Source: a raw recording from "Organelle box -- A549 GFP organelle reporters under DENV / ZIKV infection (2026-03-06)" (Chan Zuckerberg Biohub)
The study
Live human A549 lung adenocarcinoma cells, each well carrying one GFP-tagged organelle marker (MAP4, TOMM70, VPS35, ATG101, ATP1B3 or PEX3), were imaged in 3D every 6 h on a spinning-disk confocal, in two uninfected wells, a Dengue-infected well and a Zika-infected well.

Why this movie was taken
It is one field of many in a survey of organelles during infection, not chosen for what it shows, and may be uneventful. This is well D3, with Zika virus added. Left panel: GFP-tagged VPS35, marking retromer/endosomes, as a maximum projection that may not span the whole cell depth (reduced in size, gamma 0.7, fixed contrast; the brightest parts can saturate). Right panel: label-free phase of the same field, one plane. 0.353 µm per pixel. Only four frames, at 0, 6, 12 and 18 h after the first; filming began a few hours after virus was added, dose not given. No channel reports which cells are infected. Cells can move, divide or detach unseen between frames. Bleaching, drift and focus are uncorrected. Fields of one well may overlap and are not independent replicates. Uninfected and Dengue fields with the same marker are available for comparison.

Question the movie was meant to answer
Do the VPS35 signal, cell shape or cell layer change over 18 h in a Zika-exposed well, and if so, how?

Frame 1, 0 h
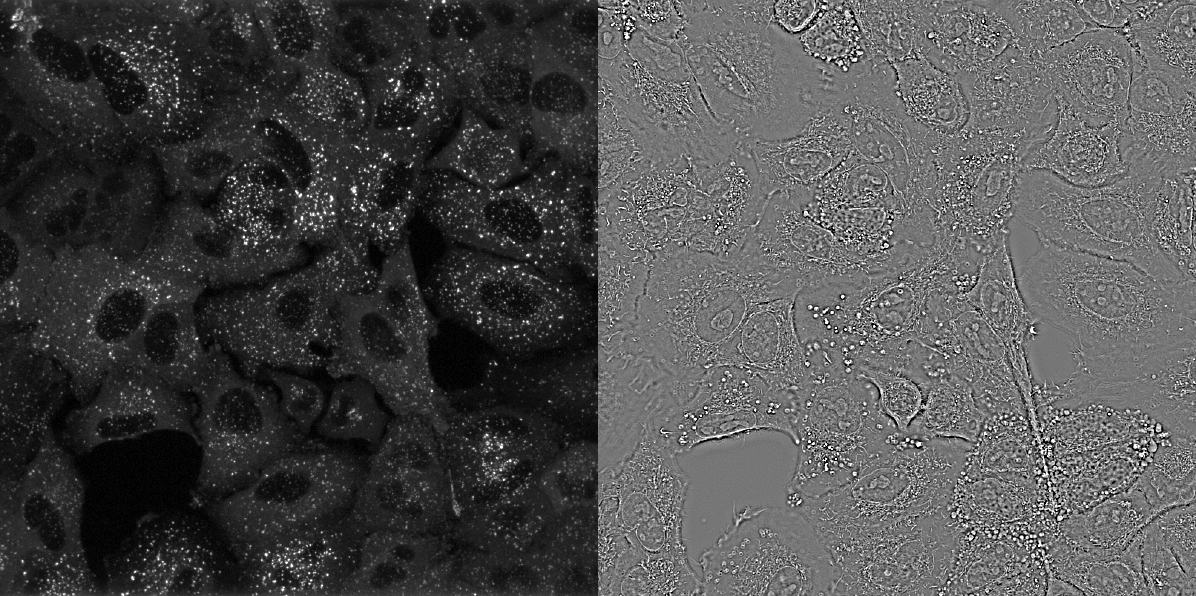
VPS35 is the core of retromer, a coat complex that assembles on endosomes and sorts selected membrane proteins back to the Golgi or plasma membrane, sparing them from lysosomal degradation. In these A549 cells the tagged protein sits in two pools: a diffuse cytosolic haze that is largely excluded from nuclei, and discrete puncta that are most likely retromer-coated endosomes. The puncta spread through the cytoplasm and gather beside many nuclei, as expected where endosomes are carried toward the microtubule-organising centre. Dots overlying nuclei probably lie above or below them, merged by the projection.

In other work, Zika enters by endocytosis, fuses from acidified endosomes and replicates on remodelled ER, and it can eventually vacuolate and kill cells. The movie asks whether endosomes or the cell layer change along that course.

At this start, a few hours after virus was added, most cells are flat and spread in a nearly continuous sheet with a few bare gaps. Endosome number and brightness already differ between neighbours, and some cells are packed with refractile granules, possibly lipid droplets or other vesicles. One such granular cell near the centre also has dense, bright VPS35 puncta. With no infection marker, this variation cannot be assigned to Zika and serves as the baseline.

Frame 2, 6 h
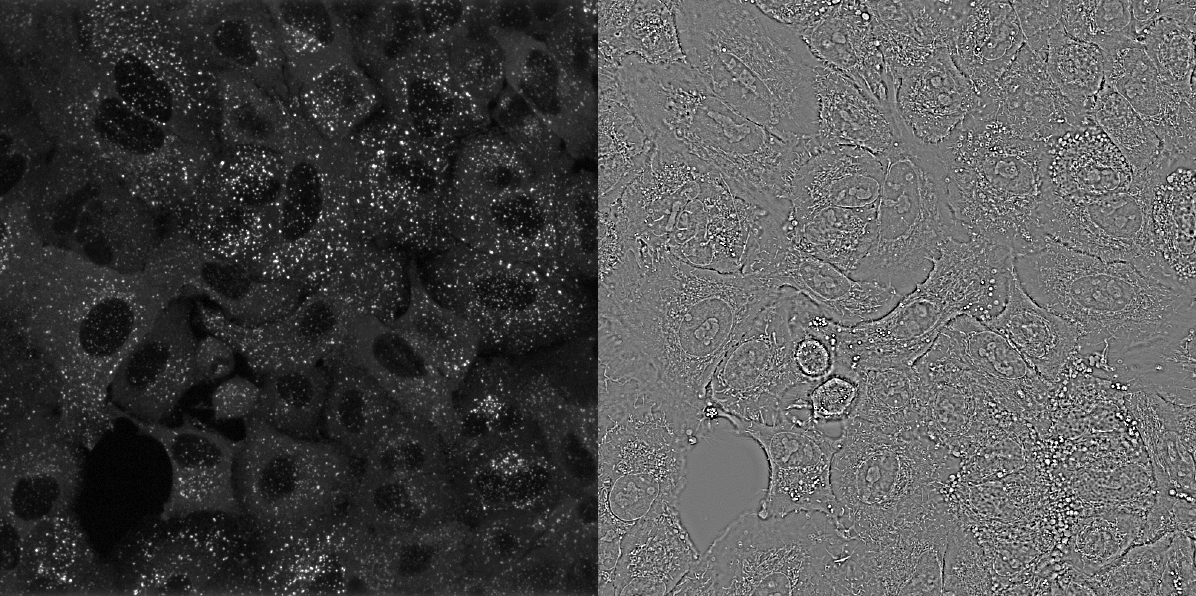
The cells keep crawling and spreading, and the sheet closes part of its bare space. Cells now cover most of the gap to the right of centre, and the lower-left gap has narrowed by nearly a third, from about 1,600 to 1,100 µm². A sheet still able to fill gaps shows no widespread cytopathic damage at this stage.

The clear exception is a touching pair of small, compact cells beside a central gap, now rounded and phase-bright. Two small cells lay near there earlier, one of them already compact and sharp-edged, but other cells moved through the same area, so the pair's origin is uncertain. Their VPS35 haze is brighter than in most flat neighbours, most simply because a thicker cell projects more cytosol. Rounding could mean loosening adhesion, early death or recent division; nothing links it to Zika.

Elsewhere retromer remains on scattered and juxtanuclear puncta, without obvious collapse or swelling of endosomes. In several flat cells, including the granular one at the edge of the lower-left gap, the puncta gather on one side of the nucleus, an ordinary polarised arrangement already present in some cells at the start. The granular central cell looks less granular yet its area keeps dense puncta, while other cells at the right have become granular, so granularity and VPS35 density need not go together; focus may contribute.

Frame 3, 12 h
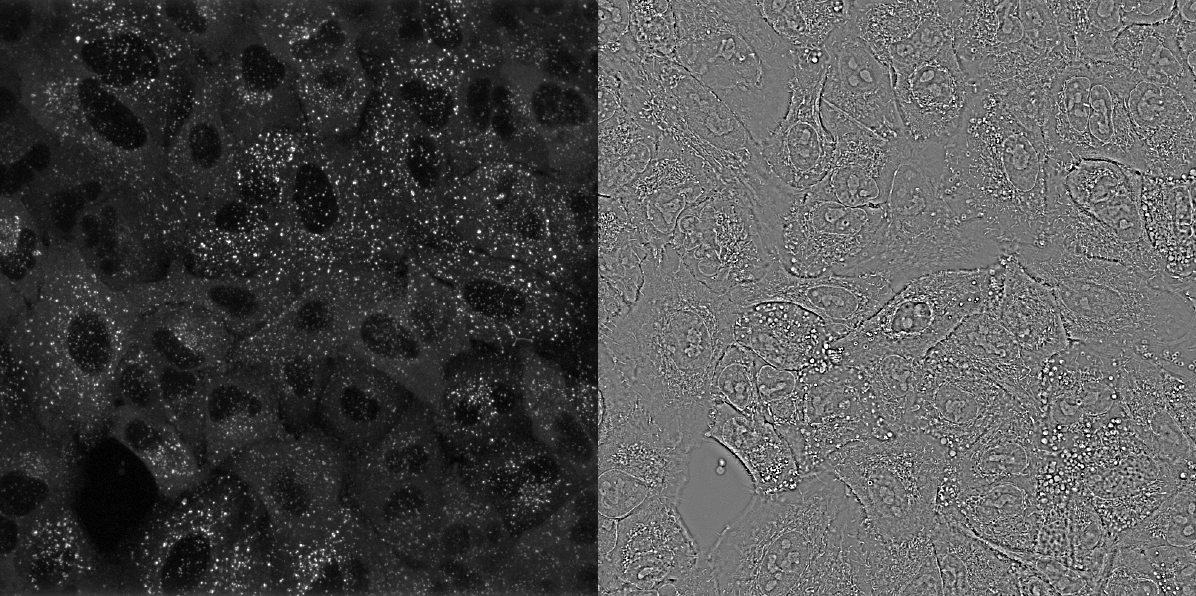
The sheet keeps healing: cells have closed the central gap beside the rounded pair, and the lower-left gap has shrunk again, to about 880 µm². No phase-bright round cells remain there. The rounded pair and one flat neighbour have given way to four flat nuclei: two small adjoining ones near where the flat neighbour lay, and two larger, indented ones nearer the rounded cells' former places. The pair may have re-spread, but the small nuclei could be daughters of either, or a cell may have crawled in; detachment of the pair and replacement by neighbours is also possible. The cells' identities and fate are therefore open.

Several cells around the closed gap and at its lower-left edge are now more compact and granular, with sharper borders. VPS35 puncta sit on one side of the nucleus in three of them. In the cell at the lower-left gap this continues the arrangement seen at 6 h; in the other two it may be newly formed as cells thickened or repolarised, with endosomes probably held near the microtubule-organising centre. Similar clusters occur in uninfected wells, so they are not a sign of Zika. Granular cells occur there too.

Granules, possibly lipid droplets or swollen vesicles, are still plentiful at the lower right but no more so than at 6 h. Retromer puncta persist without a general loss or enlargement.

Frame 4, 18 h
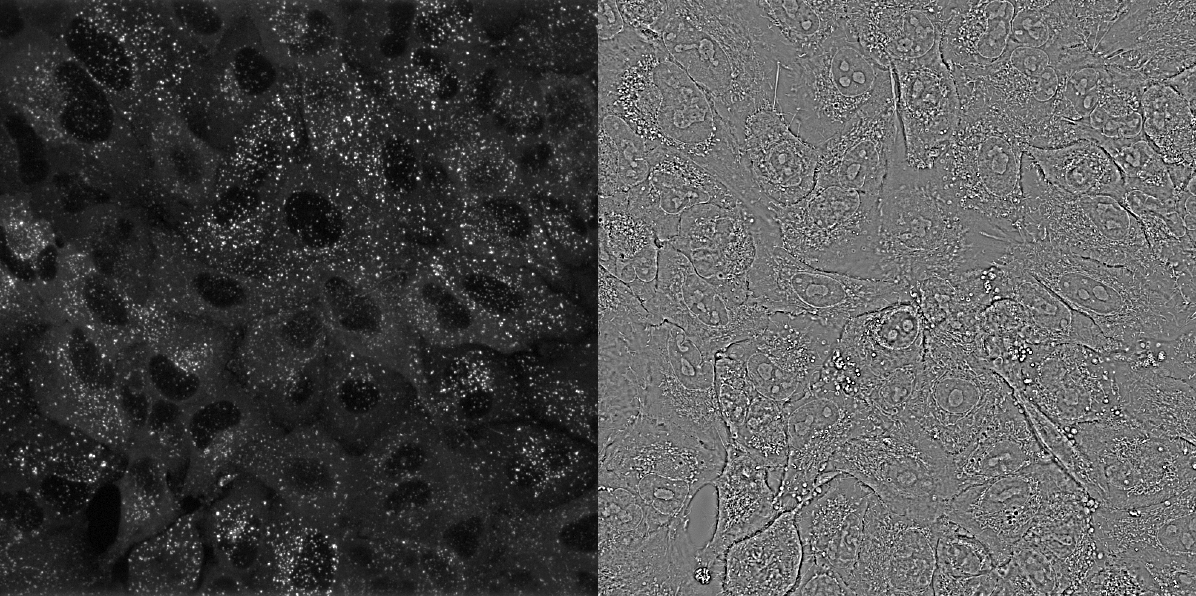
The sheet is still closing: the cells flanking the lower-left gap have pushed together, leaving a slit of about 250 µm², though a very small opening has probably appeared between cells beside it. The two small adjoining nuclei remain side by side, so those cells have stayed viable for another 6 h, but this does not establish whether they came from the rounded pair.

Granules have receded locally rather than everywhere. Around the healed central gap and at the lower right, cells look flatter and smoother, and the lower right holds clearly fewer refractile granules than at 12 h. Others persist in clusters, many along cell borders, and a large cell at the upper left is now granular, so the field as a whole keeps about as many as at 12 h. Granule turnover, cell movement or focus could explain this redistribution; it argues against steadily progressing vacuolation.

Near the centre-left, VPS35 puncta still gather in the concavity of a kidney-shaped nucleus, and a neighbour shows a similar one-sided cluster. Endosomes held near the microtubule-organising centre would look like this. In other work Zika replication vesicles also cluster beside the nucleus there in most infected A549 cells by 24 h (PMC13288479), but indented nuclei with VPS35 clusters occur in uninfected wells too, so the shape cannot identify infection. Retromer is otherwise still punctate, with differences between cells.

Over 18 h the layer filled in without widespread cytopathic damage or a uniform VPS35 change. In A549 cells at a known dose, Zika-induced rounding becomes measurable only around 24 h after infection (PMC9431523), so this film may end too early.

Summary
VPS35 is a core subunit of retromer, which assembles on endosomes and sends selected membrane proteins back to the Golgi or plasma membrane instead of to lysosomes. At 0 h the A549 cells carry VPS35 on scattered and juxtanuclear puncta, over a cytosolic haze that largely spares the nuclei. Puncta number and brightness already differ between neighbours. By 6 h the cells have spread over most of the right-hand gap, while two small cells beside a central gap are rounded. By 12 h the central gap is closed and only flat cells lie there; whether they are the rounded pair re-spread, daughters or newcomers is unclear. The lower-left gap shrinks throughout, from about 1,600 to 250 µm², with probably a very small opening beside it at 18 h. Refractile granules fall steadily at the lower right, appear in compact cells around the healed gap at 12 h, and shift among cells, without a field-wide rise. Retromer stays punctate, with one-sided clusters beside some nuclei in every frame, probably near the microtubule-organising centre.

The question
The movie answers this partly. The cell layer changes clearly: cover rises from about 93 to 99% of the field, two cells are rounded at 6 h, and some cells are compact and granular at 12 h, then flatter at 18 h. VPS35 shows no uniform loss, swelling or collapse: its signal per covered area stays within a few per cent and bright puncta rise only slightly, about 25 to 28 per 1,000 µm². Four uninfected fields from two wells behave alike: gaps close, signal and puncta per covered area change little or rise modestly, and rounded cells, granular cells and one-sided VPS35 clusters all occur. A second field of the Zika well also fills in. Nothing seen here is therefore specific to Zika. This field does hold more granules than those controls, but already at 0 h, and it began much denser (controls about 64 to 69% covered); the second Zika field does not share the excess. An effect in a few cells cannot be excluded, because infected cells are unmarked, only four frames exist and filming may end too early: in A549 cells at a known dose, Zika-induced rounding becomes measurable around 24 h after infection (PMC9431523).

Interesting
1. Bright granules at the lower right more than halve between 0 and 18 h, while dense VPS35 puncta remain in that area. Lipid droplets or lysosome-related vesicles may turn over independently of retromer. Confidence is moderate for the loss and low for identity, since focus or cell movement could contribute; granule density also falls in uninfected fields. Lipid and lysosome dyes with frequent z-stacks would test this.

2. VPS35 puncta gather in the concavity of a kidney-shaped nucleus at 12 and 18 h. A centrosomal endosome cluster may occupy the indentation. Zika replication vesicles cluster at the same place in infected A549 cells (PMC13288479), but indented nuclei with VPS35 clusters are also present in uninfected wells. Confidence is moderate for the association and low for cause. Centrosome and viral-antigen staining, with brief nocodazole treatment, would test it.

3. The rounded pair and one flat neighbour at 6 h are replaced by four flat nuclei at 12 h, suggesting a division, re-spreading or an incoming cell. Confidence is moderate for the change in number and low for any one fate. Imaging every 10 minutes with a chromatin marker would decide.

